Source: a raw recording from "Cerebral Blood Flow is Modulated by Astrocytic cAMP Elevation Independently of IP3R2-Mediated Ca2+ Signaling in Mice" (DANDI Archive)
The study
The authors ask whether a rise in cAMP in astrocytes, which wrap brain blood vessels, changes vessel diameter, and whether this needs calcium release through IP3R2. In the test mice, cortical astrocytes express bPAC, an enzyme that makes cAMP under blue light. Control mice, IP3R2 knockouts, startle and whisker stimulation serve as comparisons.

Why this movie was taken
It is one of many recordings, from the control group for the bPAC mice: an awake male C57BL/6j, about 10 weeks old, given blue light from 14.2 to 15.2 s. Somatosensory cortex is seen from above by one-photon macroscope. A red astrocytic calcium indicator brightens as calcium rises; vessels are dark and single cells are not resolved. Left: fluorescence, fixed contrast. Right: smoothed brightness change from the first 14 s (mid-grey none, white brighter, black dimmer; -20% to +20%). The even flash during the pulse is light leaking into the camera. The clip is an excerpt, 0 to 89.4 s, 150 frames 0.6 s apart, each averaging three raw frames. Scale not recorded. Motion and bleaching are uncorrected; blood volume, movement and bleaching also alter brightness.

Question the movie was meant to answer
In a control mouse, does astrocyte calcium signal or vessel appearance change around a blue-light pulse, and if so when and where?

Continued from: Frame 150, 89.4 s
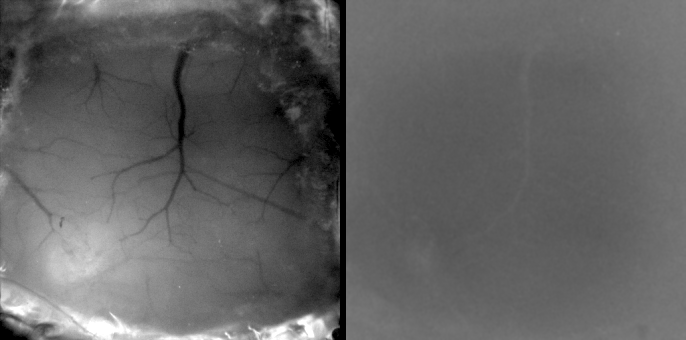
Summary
Astrocytes tile the cortex and wrap its vessels. In other work, arousal releases noradrenaline, which raises calcium across many astrocytes at once [PMC10089924], while mural cells set vessel tone. Here the indicator's brightness mixes pooled astrocyte calcium with blood absorption and diffuse light. Sideways brain movement stayed below 3% of the central trunk's width, too little to brighten the tissue directly.

The cortex was quiet until 7.8 s, brightened broadly from 9.6 to 12.6 s (about 6%) and fell back by 13.8 s. Blue light leaked into the camera at 14.4 s, and the tissue was near baseline again by 15.6 s. It dimmed slightly by 19 s and stayed quiet to about 31 s. Three more brightenings followed, peaking near 36.6 s (about 9%, 11% on one side of the trunk), 65.4 s (5 to 6%, 7% on that side) and 77.4 s (about 9%, 11% on that side). Each lost half its height in about 1 to 2 s, somewhat faster than the roughly 2 s light-evoked fall in a bPAC mouse, then tailed off slowly. The tissue ended about 5% below its pre-pulse average, partly through bleaching. Spontaneous arousal or movement is my best guess for all four; the same mouse under anaesthesia shows none.

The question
The movie answers this partly. No obvious calcium rise is locked to the pulse: the 14.4 s flash is leaked light, it is gone at 15.6 s, and the cortex stays dim through 27.0 s. A bPAC mouse given the same pulse length stays about 20% above baseline for 2 s or more afterwards, so a response that large would have been seen. The next brightening starts about 17 to 18 s after the light, and a similar one preceded it at 9.6 s, so the light is an unlikely cause. The trunk's measured width varied by only about 3%, near the measurement scatter. It paled briefly at 15.6 to 16.2 s, but it was already swinging.

Small responses could be hidden by the flash, the unsettled baseline and bleaching. One trial does not speak for all controls: another awake control mouse was about 10% above average just after its pulse. Two other awake control recordings also brighten at about 8 to 11 s, so a cue in the protocol could trigger the first episode.

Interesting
1. The side of the trunk that gains most in the second to fourth episodes is among the dimmest areas as they collapse (38.4, 67.8, 79.8 s). Stronger local astrocyte activation followed by blood refilling could explain this, as could uneven indicator expression. The pattern is fairly clear but its cause uncertain. Haemoglobin imaging and a calcium-insensitive reference would separate them.

2. The trunk follows a sequence in each episode: paler than tissue at onset (9.6, 34.8, 64.2, 74.4 s), relatively darker during collapse, then paler again (15.6, 43, 69.6, 81.6 s). The first two phases recur in another awake recording of this mouse and are absent under anaesthesia. Early emptying then refilling of a probable vein would fit, since locomotion in other mice causes an early haemoglobin loss in large cortical veins [PMC11931294]. Confidence is moderate for the sequence, low for the cause. Line-scan diameters, haemoglobin imaging, and pupil and movement tracking would test it.

3. Fast collapses give way to slow tails (38.4 to 42 s, 79.8 to 86.4 s). Blood may return quickly while astrocytes clear calcium slowly, but clearance could also share the fast phase. Confidence is moderate for two phases, low for the cause. Blocking noradrenaline receptors, or repeating in IP3R2 knockouts, should shrink a calcium part.

